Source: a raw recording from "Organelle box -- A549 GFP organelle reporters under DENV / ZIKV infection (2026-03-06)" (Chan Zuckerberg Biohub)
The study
Live A549 human lung adenocarcinoma cells, each well carrying one GFP-tagged organelle marker, were imaged in 3D every 6 h on a spinning-disk confocal. Conditions were two uninfected replicate wells, Dengue virus and Zika virus. Filming began a few hours after virus was added to the infected wells; no dose is given.

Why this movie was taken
It is one uninfected control field (well A1) of the MAP4 set, for comparison with infected wells C1 (Dengue) and D1 (Zika). It was not chosen for what it shows and may be uneventful. Left panel: GFP-tagged MAP4, a microtubule marker, as the archive's maximum projection, which may not span the full cell depth; gamma 0.7, fixed contrast, brightest parts can saturate. Right panel: label-free phase of the same field, one plane, reconstructed from brightfield. There is no nuclear, membrane or infection channel. Scale 0.353 µm per pixel. Four frames, at 0, 6, 12 and 18 h after the first frame; cells can move, divide or detach unseen between them. No bleaching, drift or focus correction was added. Fields of one well may overlap and are not independent replicates.

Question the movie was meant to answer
How do the MAP4 signal and the shape, number and arrangement of uninfected cells compare across 18 h, as a baseline for the infected wells?

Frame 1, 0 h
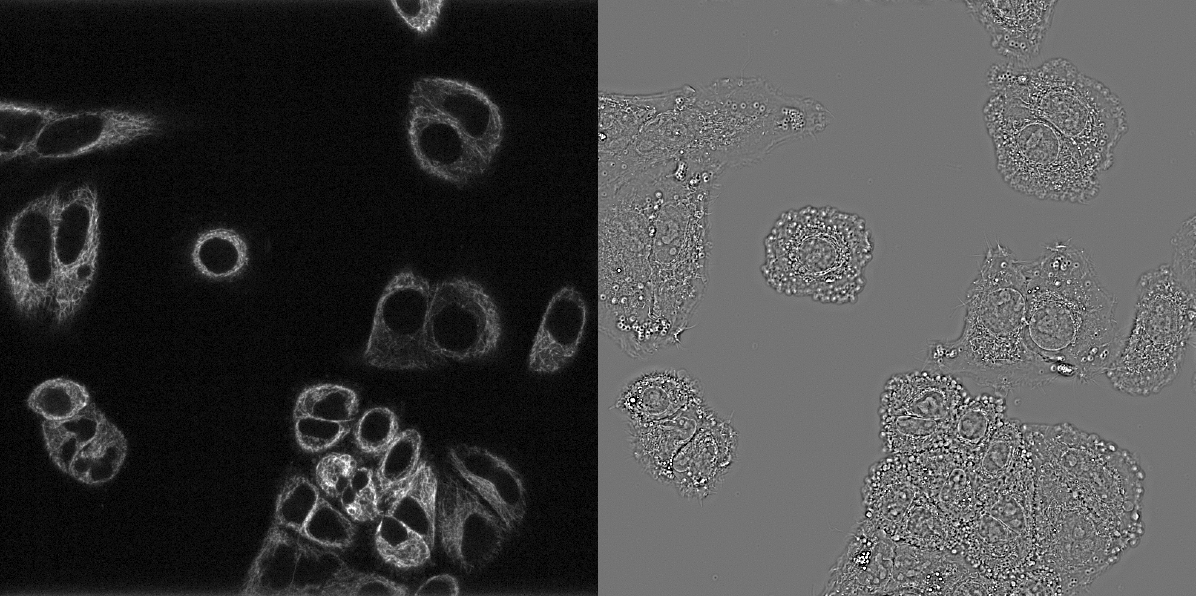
These A549 cells are lung epithelial tumour cells growing as islands, pairs and singles with open substrate between them. Their microtubules organise organelle positions, carry vesicle traffic, support cell shape and rebuild into a spindle at each division. MAP4 binds along the microtubule lattice and, in other work, stabilises it, with phosphorylation loosening its grip at mitosis; the GFP signal therefore reports both microtubule arrangement and how much tagged MAP4 each cell carries. In Zika infection, microtubules reorganise around a compact viral compartment beside the nucleus [PMC8699624], so this uninfected field shows how much the network changes through growth, movement and division alone.

Most cells are in interphase: MAP4 filaments wrap dark, MAP4-free nuclei, and no clear spindle is visible. Spread cells hold a looser mesh, while the small cells packed in the lower island have dense, brighter cages, probably because they are taller. Several close pairs could be recent sisters, though their history is unseen. In phase, rows of small round bodies, probably membrane blebs pushed out by cortical contraction, edge the lone cell and much of the island.

A few cells in the island and the lower-left group show irregular or multiple dark compartments. In one island cell, phase shows a single oval nucleus beneath several of them, so MAP4 filaments probably cross or indent that nucleus. The lone cell's MAP4 ring is much narrower than its phase footprint, and the island's cages stand apart although its cells touch in phase; the projection therefore probably misses microtubules in thin, flat margins.

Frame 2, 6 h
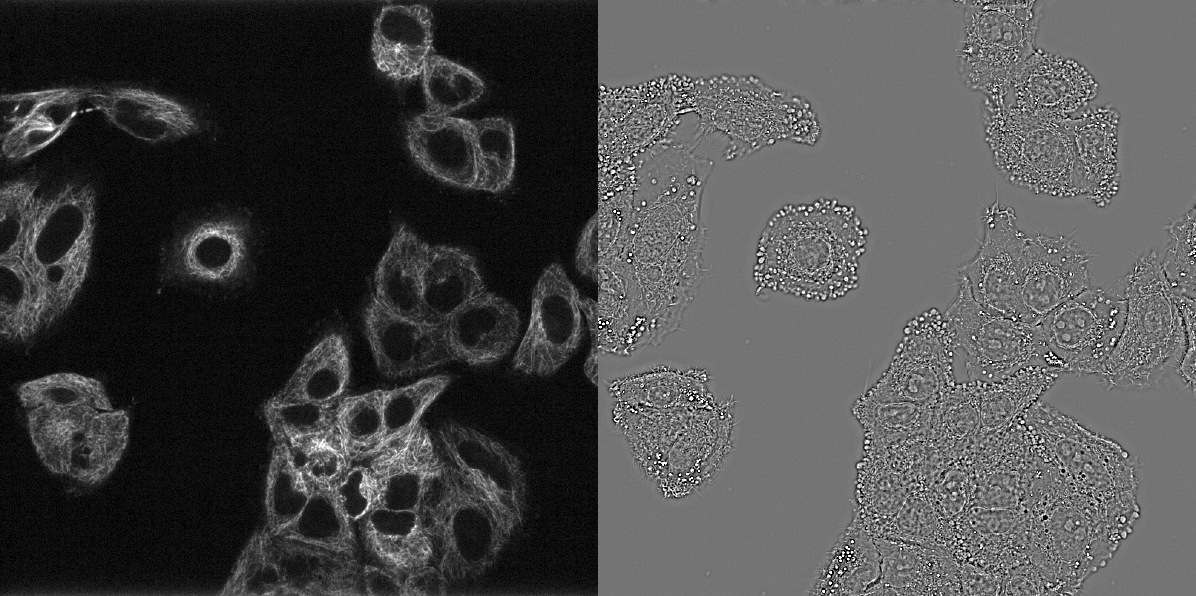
The cells are probably multiplying, with interphase microtubule networks intact, and blebbing at their free margins has intensified. Where two dim cells sat above the island, four cells now share a similarly low MAP4 level and have smaller nuclei, several beside a small MAP4 focus, perhaps a centrosome. Both parents probably divided between frames and rebuilt their arrays, though arrival of neighbours is possible. The upper-right chain also gained a cell, of unclear origin.

Bleb-like round bodies, roughly twice as dense along free edges as at 0 h, still ring the lone cell and now also edge the upper-left group, whose margin was smooth before. Blebs form where contractile actomyosin pressurises the cytoplasm [PMC3989058], so cortical contraction probably rose, without visible collapse of the microtubules.

Several upper-island cells have sent out pointed, filament-filled extensions, and their contact with the dim cells has broadened. Elsewhere in the island much of the apparent flattening is uncertain: its MAP4 area grew by about a third, but its phase footprint by only about 5%. The lone cell behaves likewise, its MAP4 area rising about 1.7-fold while its footprint gains about 10%. A deeper, more basal sampled layer would explain both.

At upper left a gap has opened, and a thin, beaded MAP4-rich strand about 9 µm long follows its edge between two cells that still touch above it. It is perhaps a late cytokinetic bridge or a stretched tether.

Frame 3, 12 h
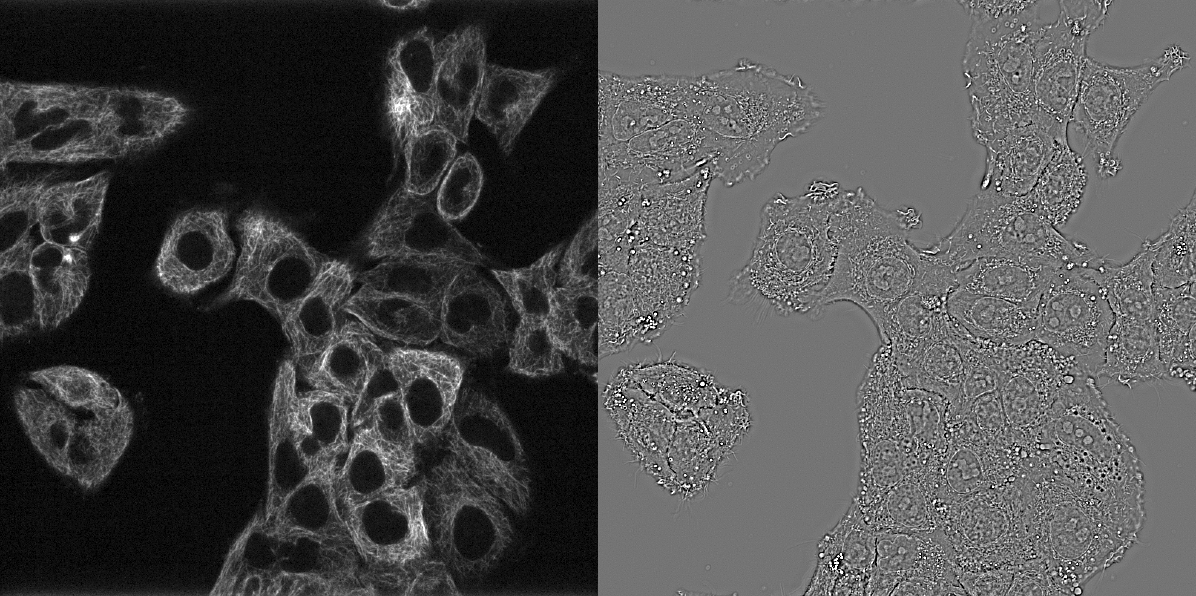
The separate islands are joining into one sheet through migration, spreading and division, with interphase microtubule networks intact. From the island's upper margin, MAP4-rich cells now reach the formerly lone cell; they probably crawled there, though a division of the lone cell is possible. One of the dim four moved up to meet the upper-right chain. Filaments running along these stretched cells probably support their polarity and traffic.

Margins have changed their way of protruding. The blebs that ringed the lone cell and edged the upper-left group are largely gone; ruffles, thin lamellae and trailing fibres replace them, fitting a switch from contraction-driven blebbing to actin-driven advance. Some blebs persist along the island.

Two divisions probably occurred. Near the right edge, two smaller nuclei replace one large one. In the mid-left group, two daughter-like cells with irregular dark compartments occupy a large cell's place, with paired MAP4-bright foci about 7 µm apart on either side of their border; these could be bundles flanking a midbody or the daughters' centrosomes. No spindle was caught.

The upper-left strand and its gap are gone, leaving the strand's identity unresolved. In the island, most dark compartments are now single and rounded, but one notched nucleus has a small satellite compartment. The lone cell has not spread: its footprint, about 1,100 µm², is no larger than before, so the fuller MAP4 mesh within it reflects a changed sampled depth or a rearranged cell body.

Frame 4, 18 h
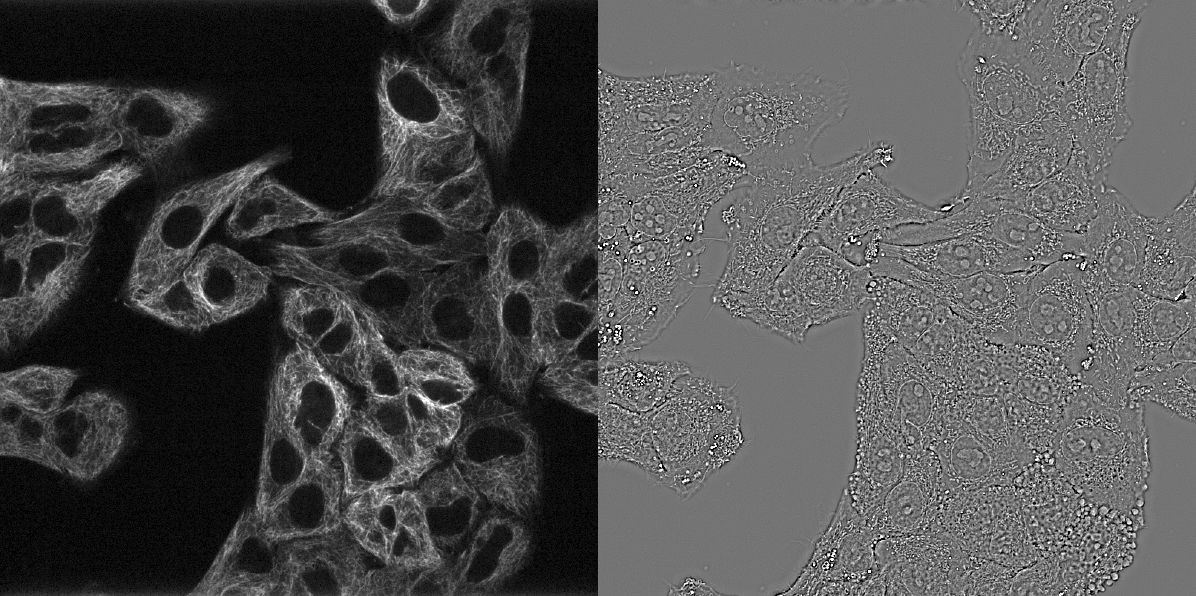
The islands continue to merge, and their microtubules are reorganising with cell shape while the interphase networks persist. The dim cells above the island have elongated, with MAP4 filaments running lengthwise into tips that reach the formerly lone cell's group. Within that group, one cell is now drawn out into a long filament-rich process, and in phase its margin meets the thin lamella of the upper-left sheet, although a MAP4-poor strip remains between them. Such alignment probably supports polarised traffic as the cells crawl, but individual identities are uncertain after 6 h. No spindle is visible.

The mid-left MAP4 foci are gone. In phase, the two daughter-like cells now have separate nuclei with several small nucleoli, which supports a completed division there; if the foci flanked a midbody, abscission may have removed them, though they could lie outside the sampled depth.

In the lower island, MAP4 filaments now cross the place where one cell had a single round nucleus, leaving several dark compartments. Phase resolves no distinct nuclei there, so a lobed nucleus and filaments passing over one nucleus both remain possible. Nearby, a dense patch of bleb-like bodies covers the margin. Blebs edged this same island at 0 and 6 h, so this is a denser local return of an earlier behaviour rather than a new sign of damage, and MAP4 filaments persist beneath it. Such irregularities occur here in the uninfected well, and alone would not indicate infection.

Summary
These uninfected A549 cells turn separate islands into a more continuous epithelial sheet by spreading, crawling and probably dividing. Microtubules carry traffic and support cell polarity, actin is thought to drive the advancing edges, and MAP4 binds and stabilises the lattice. At 0 h, island cells hold dense MAP4 cages around their nuclei, and the lone cell and island are edged with blebs. By 6 h blebbing is denser and reaches the upper-left group, some island cells have extended filament-filled points, and four dim cells occupy the place of two, probably after division. By 12 h, ruffles and lamellae replace many of the blebs and cells bridge the island, the lone cell and the right-hand groups; paired MAP4 foci between daughter-like cells suggest a late midbody or their centrosomes. By 18 h, the bridging cells are elongated with lengthwise filaments, the foci are gone and each daughter-like cell has its own nucleus. Interphase arrays are present in every frame and no spindle was caught, as 6 h gaps would easily miss mitosis. Late in the movie, a dense patch of blebs returns on one island margin.

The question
The movie answers this partly. Cell number rises, by rough count from the high twenties to the low or mid forties (0 versus 18 h), although cells entering the field contribute. In phase, cells cover about 44, 51, 61 and 68% of the field at the four times, and islands merge mainly between 6 and 12 h. MAP4 stays filamentous and perinuclear. Its level per cell group hardly changes, the island staying about twice as bright as the dim cells, and few pixels saturate. The mesh looks more extended, filling about half of the cell area at 0 h and three quarters at 18 h, but sampled depth confounds this: in another field of the same well that fraction falls as the cells spread. Phase footprint is the safer measure of spreading. Division is inferred, and one field cannot show well-to-well variation. Infected wells must therefore be judged against changing density, and irregular dark compartments or marginal blebs alone would not indicate infection.

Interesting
1. The lone cell is edged with blebs at 0 and 6 h, then shows ruffles and trailing fibres once neighbours touch it at 12 h, without a larger footprint. Contact might calm cortical contraction, but the upper-left group also lost its blebs, so a shared change such as medium or temperature is possible. Confidence is high for the change, low for the cause; 1 min phase imaging with a myosin inhibitor, with and without E-cadherin blocking, would test this.

2. The dim pair gives way to four similarly dim cells by 6 h, and dim cells persist there later. MAP4-reporter level may be inherited across division. Confidence is moderate for the pattern, low for lineage; tracking with a nuclear marker, plus tubulin staining, would separate reporter expression from microtubule density.

3. Some cells show several dark compartments in the MAP4 signal, in the island at 0, 6 and 18 h and in the lower-left group, and one island nucleus has a small satellite at 12 h. At 0 h one oval nucleus in phase underlies several compartments, so filaments crossing or indenting a nucleus can produce the pattern; lobed or multiple nuclei and vacuoles remain possible elsewhere. DNA and lysosome dyes would distinguish them.

